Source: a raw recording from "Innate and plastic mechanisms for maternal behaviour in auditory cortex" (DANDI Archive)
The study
Mouse pups away from the nest emit ultrasonic distress calls, and virgin females can come to retrieve them while co-housed with a mother and litter. The authors imaged calcium in excitatory or inhibitory auditory cortex neurons of female mice during tones, recorded pup calls and calls morphed to be faster or slower, asking how much call sensitivity is innate and how experience and oxytocin shape it.

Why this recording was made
It is one of many, and was not chosen for what it shows. Mouse NV39 (C57BL/6), a pup-naive virgin, was imaged at baseline, before co-housing; she was later imaged again after she began retrieving. Calls with changed inter-syllable intervals were played, but sound times are not stored. The single grey panel is in vivo two-photon imaging of a calcium indicator (type not recorded) in excitatory neurons; a cell brightens as calcium rises with firing. The clip is a 59.14 s excerpt (raw frames 917-1150 of 1220), about 0.26 s per frame, with a 3-frame running mean (0.8 s), slight spatial smoothing and fixed contrast. Motion and bleaching are uncorrected; scale is not recorded; the view may be rotated or mirrored.

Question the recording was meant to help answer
Do excitatory neurons in a pup-naive female respond to pup calls of different tempo, and if so, which cells and to which tempos?

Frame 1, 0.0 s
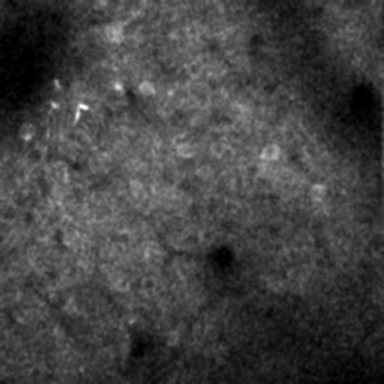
This is a patch of auditory cortex in a living, pup-naive female, where excitatory neurons sit in a dense felt of their own dendrites and axons. Sound reaches these cells through the thalamus and neighbouring cortical neurons, while local inhibition keeps firing sparse and brief. Spikes open voltage-gated calcium channels, and the indicator brightens within a fraction of a second, then fades over roughly a second as calcium is cleared. The experiment varies the gaps between call syllables, asking which neurons follow which tempo before maternal experience; other work suggests that naive responses favour natural call rates and broaden with co-housing.

At this moment most of the population appears quiet or only weakly labelled. A few somata stand out as rings, because the indicator is largely kept out of the nucleus, and one rounder cell looks filled, perhaps from heavy expression or a nucleus that has taken up indicator. The sharply bent bright structure and nearby spots are probably neurites crossing the plane, though autofluorescent material is possible. Dark patches are probably blood vessels, or their shadows from above. One frame cannot separate high calcium from high expression, so these bright cells are a baseline, not yet responses.

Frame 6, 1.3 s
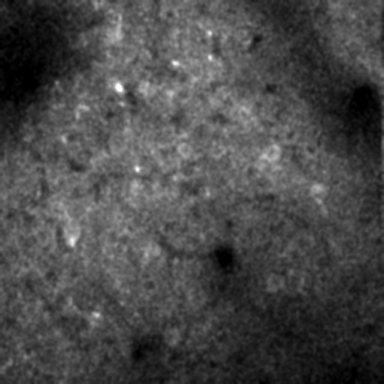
A group of neurons begins to fire together within a second, while one neurite finishes an earlier event. The tapered soma, probably a pyramidal cell with a dendrite at its pointed end, and a lower soma near the second vessel both start to brighten at about 1.0 s. The felt of dendrites and axons around them brightens too, with several new puncta, as expected when local input rises along with somatic firing. The spot beside the filled soma strengthens by roughly half, while the bent process loses about half of its signal, a gradual decline that fits calcium being cleared after activity before the recording began.

A change of focus explains this poorly. The capillary gaps, dark nuclei and far-side ring-shaped somata keep their pattern, and sideways movement is only a few hundredths of a soma width. The gaps look sharper mainly because the tissue around them is brighter, and the filled soma stands out less for the same reason. Neighbouring structures also change in opposite directions. Shared sensory input or spontaneous network activity could start such an event; with no sound times it cannot yet be called a call response.

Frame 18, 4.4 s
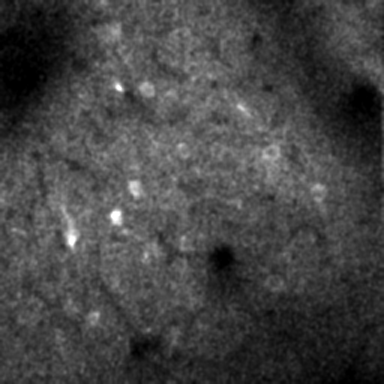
The shared event becomes a strong burst in at least four neurons, and three of them probably fire a second burst within two seconds. Two compact neighbouring somata, nearly invisible before, brighten with the tapered cell and the lower soma and reach a first peak at about 2.0-2.3 s. The compact pair and tapered cell dip around 3 s and rise again to about 3.8-4.1 s. The lower soma does not join the second rise; it fades smoothly, with a time constant near 1.5 s, as calcium clearance predicts. A change of depth should not separate these cells so cleanly.

A thin process running from the lower compact cell lights up around 3.1-3.8 s, probably a dendrite invaded by back-propagating spikes. The puncta and the general neuropil glow fade between the bursts, which makes the faint ring-shaped somata stand out again without their having moved. The spot beside the dark gap follows its own course, dimming by 3.6 s and returning by 4.4 s. The compact somata probably look filled because bright cytoplasm is blurred and partly clipped, so nuclear indicator need not be assumed. Shared input is likely within the group, but no tempo can be assigned.

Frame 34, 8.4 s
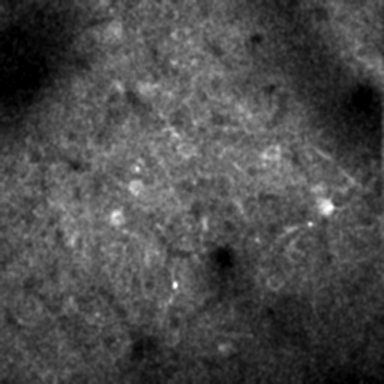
One far-side neuron fires a strong burst while the earlier group falls silent. It touches a ring-shaped soma seen from the start. Its cytoplasm begins to brighten near 5 s, climbs faster from about 6.4 s and peaks at 7.7-7.9 s. A curved, probably dendritic process lights up from about 7.4 s, and a thin straight process leaves the soma on its far side. Spikes accumulating over one to two seconds and spreading back into the dendrites could produce this slow build-up. The curved process is still bright at 8.4 s, while the soma has begun to dim.

The touching soma and the next ring-shaped soma change little and keep their places, so the brightening belongs to one cell and not to a new slice of tissue. The compact pair, tapered cell and lower soma lose most of their signal over the second or two after 4 s, as expected for clearance after a burst. By 8.4 s fine neurites and the lower compact cell are brightening elsewhere, the start of another event. Without sound times, no tempo can be assigned.

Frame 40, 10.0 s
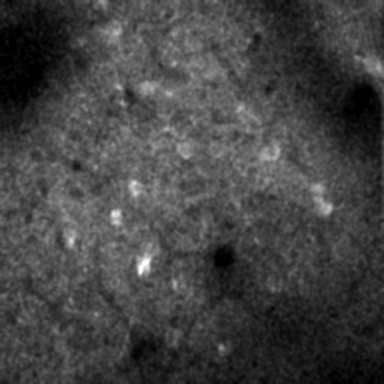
The population fires its broadest event so far: the compact pair, the tapered cell, the lower soma and several new cells and neurites light up within about half a second. The pair and tapered cell peak at 9.0-9.2 s, the same cells that fired together near 2 s. A branched neurite, fine processes around the round vessel and somata near the edge join them, and the neuropil brightens by about a tenth. This is probably a wave of common input, since the far-side ring-shaped somata and the steady ring beyond the round vessel keep their form through the peak.

The angular soma below the pair follows slightly later. It is barely visible at 8.4 s, reaches the contrast limit by 9.2-9.5 s and is still bright at 10.0 s as the others dim. That lag fits later or longer firing in one member of the network. The far-side neuron, already declining, pauses in its decay near 9.0-9.5 s, perhaps from a few more spikes. By 10.0 s most neurites have cleared while the somata remain visible, the order expected when thin processes extrude calcium faster. No tempo can be assigned.

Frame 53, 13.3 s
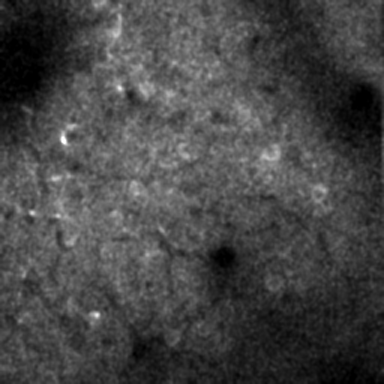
The network quiets as its neurons clear calcium, and then a different, smaller set becomes active. The angular soma fades in place with a time constant near 1.6 s and is almost gone by 12 s. The compact pair, tapered cell and far-side neuron fall over the same two seconds, each from its own level, as expected after a shared burst. The mid-patch ring-shaped soma brightens modestly around 10.5 s, out of step with the rest.

From 11.8 s a short curved process around a small dark gap, probably a capillary, brightens steadily until 13.3 s, with several puncta around it. It lies more than two soma widths from the bent structure seen at the start and has a different shape, so it is a separate neurite becoming active, probably a dendritic segment. The lower soma near the second vessel begins a new rise just before 13 s. The quiet upper compact soma is now a faint ring with a dark nucleus, the usual appearance when indicator is kept in the cytoplasm. The steady rings and capillary gaps keep their form, and no tempo response can be assigned.

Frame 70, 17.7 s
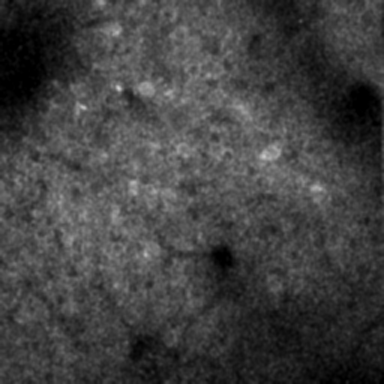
Small groups of neurites and cells fire in turn, none as strongly as in the earlier shared bursts. The curved process stays bright until about 14.3 s and then fades over the next two seconds. The lower soma peaks at 13.6 s and declines with a time constant near 1.4 s. From about 15.1 to 16.4 s thin straight neurites light up together, including one near the far-side ring-shaped soma and another beyond the round vessel, followed by a weak rise in the lower compact cell that peaks near 16.4 s. The upper compact soma hardly changes, so the pair can act separately. The bent process seen at the start then begins to brighten at 16.6 s in its original place.

The brain makes one brief sideways jerk around 14.6 s, by roughly an eighth of a soma width, and returns within about a second and a half. The animal may have moved, and arousal or movement can itself change cortical firing. The jerk could contribute to the neurites' timing, but the surrounding capillaries, dark nuclei and rings return unchanged, so these are probably calcium signals in dendrites or axons. No tempo response can be assigned.

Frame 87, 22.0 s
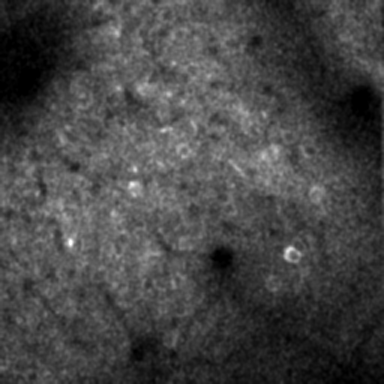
A neuron beyond the round dark vessel fires a brief burst. It is not distinguishable at 20.5 s, forms a bright ring by 21.2 s, peaks near 21.8 s and is already dimming at 22.0 s. Fast calcium entry into the cytoplasm around an indicator-poor nucleus gives this look. The faint ring-shaped soma just below it does not change. The brain jerks sideways slightly around 21.2 s, which could accompany the animal's movement, but the neuron is still bright when that shift is mostly over. Two thin neurites that lit up near 15-16 s reappear in the same places, so the same processes are active again. The tapered soma begins to brighten at 21.8 s.

The bent process rises over two to three seconds with neighbouring segments and a beaded thread, peaks at 19.5-19.7 s and fades by 22.0 s. It had also faded during the first two seconds. A neurite that returns to background between slow rises in a stable plane is better explained by sustained calcium entry than by autofluorescence. Neither event can be tied to a call tempo.

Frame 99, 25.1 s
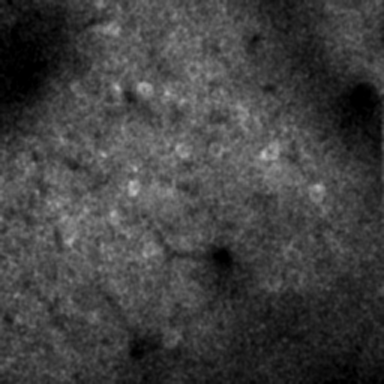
The compact pair, tapered cell and lower soma fire another shared burst while the neuron beyond the vessel clears calcium. The tapered cell leads, bright by 22.3 s; the pair rises sharply at 22.5 s and peaks at 23.0 s, and the lower soma peaks near 23.6 s. All then fade in place with time constants of roughly 1.1 to 1.5 s, the fast rise and slower fall expected of calcium entry and extrusion. The curved process beside the small gap brightens with them, peaking near 22.8 s, and the neuropil rises again. This spread of peak times across fixed cells fits one bout of common input reaching them in slightly different strength or order.

The neuron beyond the vessel decays smoothly after its 21.8 s peak, with a time constant near one second. That is an ordinary rate for a short burst here, so it strengthens the firing interpretation. By 25.1 s the rings beside the dark gap and on the far side stand out again as the surrounding glow falls.

The pair's stronger bursts fall near 2-4, 9 and 23 s, with a weak one in its lower cell near 16.4 s. Spacing near seven seconds could reflect repeated sounds or spontaneous cycling; no tempo can be assigned.

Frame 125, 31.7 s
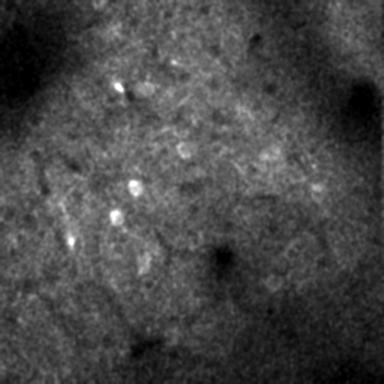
Separate cells become active one after another, ending in a new burst of the compact pair and tapered cell. The spot beside the dark gap switches on at about 28.4 s with a smaller partner. The partner peaks at 28.9 s and is mostly gone by 29.5 s, while the spot stays bright beyond 31 s, so the two can be active independently. Sustained or repeated firing in a dendritic segment or small cell could hold it up. The mid-patch ring-shaped soma then fires a short burst, rising at 30.7 s, peaking at 31.2 s and already falling by 31.7 s.

The angular soma begins to brighten at 30.7 s, and the pair and tapered cell follow from about 31.0 s; by 31.7 s the pair is very bright and the tapered cell's process is visible. This comes about nine seconds after their previous burst. The staggered start suggests input recruiting neighbouring cells in sequence, though one neuron need not drive the next. Far-side rings look softer because the neuropil is brightening, and the capillary gap stays in place. Repeated sounds or spontaneous activity could cause the recurrence; no tempo can be assigned.

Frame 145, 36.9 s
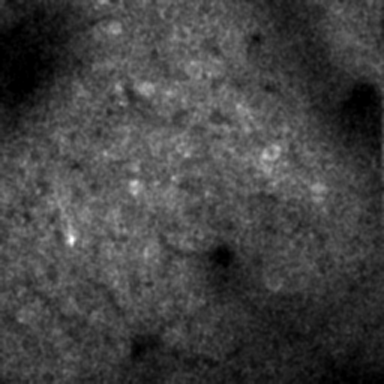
The tapered neuron and compact pair fire their most prolonged shared burst so far. The tapered soma is near its maximum by 32.3 s and stays there until about 34.6 s, while its probable apical dendrite is brightest from 32.5 to 33.8 s. The upper compact cell peaks twice, near 32.0 and 33.5 s, and the lower one at 33.3 s with a thin process. The lower soma near the second vessel peaks last, near 34.1 s. All remain in place. A plateau lasting over two seconds, with a double peak in one member, suggests repeated spike bursts and not one volley.

The pair then dims with a time constant near one to one and a half seconds. The tapered cell's dendrite is lost by about 35.1 s while its soma is still bright, as expected if the thin process clears calcium faster. Its soma pauses and rises slightly at 35.6-36.4 s, probably from a few more spikes. The angular soma peaks earlier, near 32.0 s, and is fading when the others are strongest, so it joins this group only loosely. The spot beside the dark gap also fades on its own schedule. Shared input or spontaneous activity could explain the burst; no tempo can be assigned.

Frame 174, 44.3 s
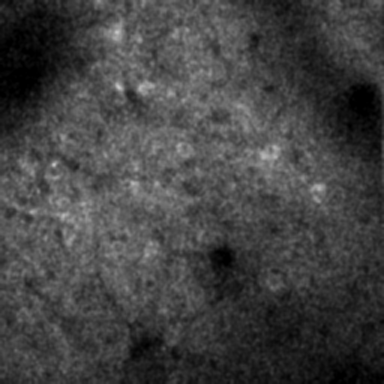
The shared burst ends and this patch of cortex becomes its quietest. The tapered soma falls to near its resting level by about 38.5 s, with a time constant near two seconds, slower than many neighbours, perhaps because a few late spikes prolonged it. The compact pair stays dim. The neuropil glow reaches its lowest level near 39 s, suggesting that local synaptic and axonal activity is reduced as well as somatic firing. Spacing of seven to nine seconds would have predicted another group burst near 40-42 s; none comes, so the recurrence is not a fixed rhythm.

The spot beside the dark gap switches on from 39.9 s, joined by its smaller partner, which peaks near 41.0 s and fades first. The spot is brightest at 41.0-41.7 s and mostly faded by 44.3 s, while the filled soma across the gap does not change. This repeats their behaviour near 29 s in the same place, so it is probably calcium in a recurrently active neurite or small cell beside a capillary. A few fine neurites appear near the tapered cell by 44.3 s. The mid-patch ring shows no transient. No tempo can be assigned.

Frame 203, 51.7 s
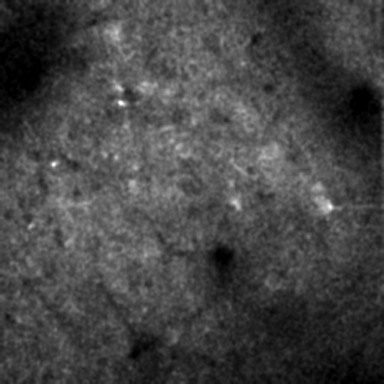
One neuron near the middle of the patch fires an isolated burst. It is indistinguishable at 45.6 s, rises from 46.1 s to a peak at 46.6 s, and fades around its dark nucleus with a time constant near 0.9 s, almost gone by 48.1 s. Almost nothing else changes at its peak, so this is one of the clearest single-cell responses and argues for sparse firing. The ring beside it and the far-side rings keep their form.

At 49.2-49.4 s the compact pair and tapered cell fire a weaker shared burst, with a compact spot just above the pair. All fade within about a second. This comes roughly 16 s after their last strong burst, which does not restore a regular rhythm.

From about 51.5 s the far-side neuron that burst near 7.9 s brightens again, with the same thin straight process leaving it. The touching ring-shaped soma stays constant, which favours renewed firing by one cell. Another small soma nearer the round vessel brightens with it, perhaps through shared input. The spots beside the dark gap begin to return too. No tempo can be assigned.

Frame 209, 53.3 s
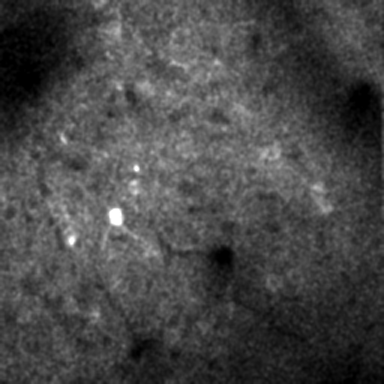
The lower compact cell fires another strong burst, this time almost without its partner. It is faint at 52.2 s, bright by 52.5 s and clipped at the contrast limit from 52.7 s. Two diverging, probably basal, dendrites light up with it and are strongest near 52.7-53.0 s. Closely spaced spikes invading the dendrites could admit calcium this fast, with temporal averaging blurring the true onset. A process from this cell was also seen around 3 and 33 s. Clipping hides the peak, so its size cannot be ranked against those earlier bursts, and may make a ring-shaped soma look filled.

The tapered cell rises from 52.5 s and the lower soma begins to follow, but the upper compact cell stays near its resting level. The group is therefore a loose one, whose members can be recruited in different combinations. By 53.3 s the compact spot just above the pair is bright as well. The far-side neuron dims in place after its own event, and the spots beside the dark gap fade. Shared input to part of the group is likely; it cannot be tied to a call tempo.

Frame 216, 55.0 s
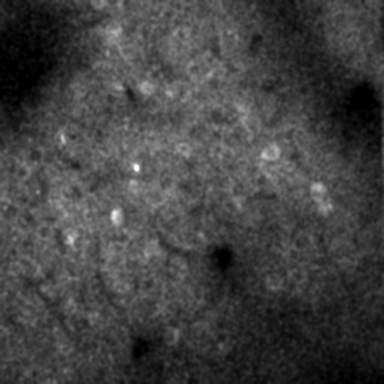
The lower compact cell clears calcium after its burst. Its basal dendrites fade first and are mostly lost by 53.8-54.0 s. The soma begins to shrink from the contrast limit at the same time and falls to about half of its clipped peak by 55.0 s, in the same place. Thin processes have more membrane per volume and typically extrude calcium faster, so this order supports firing. The fitted decay, near 1.7 s, is lengthened by clipping and perhaps by later spikes. The soma looks unevenly filled at this stage, which residual cytoplasmic calcium, blur or nuclear indicator could each explain.

Other members peak at different times. The lower soma near the second vessel and the curved process beside the small gap peak near 53.8 s with the neuropil, the tapered soma holds its level until 54.3 s, and the upper compact cell remains quiet. The compact spot above the pair stays bright from 53.5 s to 55.0 s, probably a neurite or small soma with sustained activity of its own. After 54.5 s the neuropil glow drops, and the far-side and mid-patch rings and the soma beside the dark gap stand out again. No tempo can be assigned.

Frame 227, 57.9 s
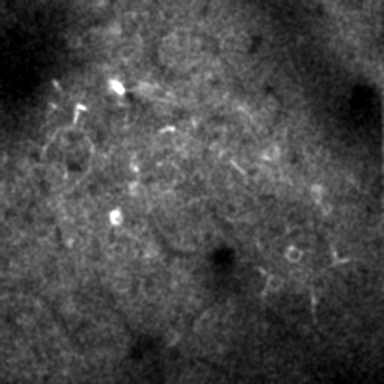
Activity builds again across several separate cells and processes after a short lull. The lower compact cell rises briefly near 56.1 s, reaches a minimum near 56.8 s and then brightens sharply to 57.9 s, probably a second burst. Its dark nucleus shows inside the bright rim, as expected for cytoplasmic calcium when the soma is less saturated. The basal dendrites do not clearly light up, so this burst may be weaker or less effective at invading them. The upper compact cell again stays near its resting level.

The bent process seen at the start and near 19.7 s brightens from 56.6 s, the spot beside the dark gap jumps between 56.8 and 57.3 s, and a thin process outlines a small gap, probably a capillary, by 57.9 s. Two thin neurites active near 15-16 and 21.5 s return as well. Around the neuron beyond the round vessel, which last fired near 21.8 s, several branched segments brighten by 57.6-57.9 s while its soma is still only a faint ring. If those branches belong to it, dendritic input is preceding strong somatic firing; neighbouring axons are the alternative. The steady rings and capillary gap keep their places. No tempo can be assigned.

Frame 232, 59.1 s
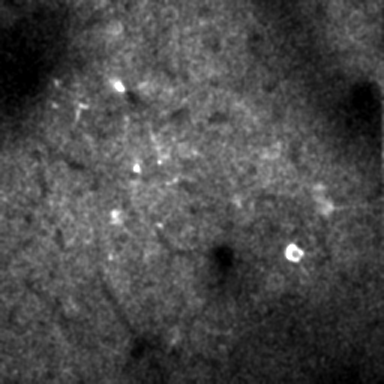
The neuron beyond the round vessel fires a strong burst, its second of the recording. Its ring brightens steeply from 57.9 s, reaches the contrast limit by 58.4-58.6 s and stays there as the recording ends. The same soma fired a shorter burst near 21.8 s, and its dark nucleus stays visible inside the ring, so calcium entry explains the rise far better than a new slice. The branches around it fade while the soma climbs, and a short process next to the soma becomes visible. That order would fit dendritic activity leading to a somatic burst, though the branches' owner is not proved. Clipping hides whether calcium is still climbing.

The lower compact cell peaks near 58.1 s and then declines, as expected after a second burst. The curved process around the small gap clears, while the spot beside the dark gap and the compact spot above the pair remain bright. By 59.1 s the far-side neuron brightens for a third time with the same thin straight process, and the neuropil is rising. Several cells are thus becoming active as the clip stops. Without sound times, even the clear burst cannot be assigned to a call or tempo.

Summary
Auditory cortical excitatory neurons receive sound-driven input through thalamus and local circuits, while inhibition keeps firing sparse. Spikes admit calcium, which brightens the indicator; pumps then clear it. Most neurons here stayed faint or steady. A minority, with their dendrites and nearby neurites, brightened within about half a second to two seconds and faded in place with time constants of roughly 0.9-1.9 s. The pattern of capillaries, dark nuclei and steady rings persisted throughout, with only brief sideways jerks near 14.6 and 21.2 s, so most changes are probably firing and not passages through focus.

The compact pair and tapered neuron fired together near 2-4, 9, 23 and 32-34 s and weakly at 49.2 s, often with a lower soma and a glow in the surrounding neuropil. None of them burst near 40 s, so no stable rhythm emerged. At 52.7 and 57.9 s the lower compact cell fired without its partner. Other cells fired alone or repeatedly: a far-side neuron at 7.9, 52.0 and 59.1 s, an angular soma at 9.5 s and more weakly at 32.0 s, a mid-patch neuron at 46.6 s, and a neuron beyond the round vessel at 21.8 s and from 58.4 s to the end.

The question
This movie does not answer the question. It shows firing in a sparse set of excitatory neurons of a pup-naive female, partly in shared bursts. It cannot show that calls caused any of it, because sound times are missing, and spontaneous activity or movement-related arousal would look the same. No cell can be assigned to a tempo, and silence cannot be called unresponsiveness. Clipping hides the size of the strongest events, and small depth shifts cannot be wholly excluded. An answer needs stimulus times, repeated trials of each tempo, motion-corrected and neuropil-corrected traces for each cell, and silent controls.

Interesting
1. The compact pair, tapered cell and lower soma form a loose ensemble. Their signals rise and fall together over the clip, yet the upper compact cell sits out the events at 52.7 and 57.9 s. In another baseline recording of this female, in nearly the same plane, the pair again brightened together, while the tapered cell's largest event came at another time. Shared input is the likeliest cause; paired recording would test connection. Confidence is moderate to high that they fire, low that they are connected.

2. Two touching far-side somata behave differently: the upper stays a faint, steady ring, while the lower bursts at 7.9 and 52.0 s and is rising again at 59.1 s, each time with the same thin straight process. Selective input or different excitability could explain this. Confidence is moderate to high; aligned sound times would show whether the lower cell follows a call.

3. The bent process is bright at 0, 19.7 and 58.4 s in one place and returns to background between, so it is probably a recurrently active neurite and not autofluorescent. A separate curved process nearby peaks near 14, 22.8 and 53.8 s. Around the neuron that bursts last, branches brighten before the soma, which may be dendritic input leading to firing. Confidence is moderate for the neurites and low for the branches' owner; tracing in a z-stack and faster imaging would test both.

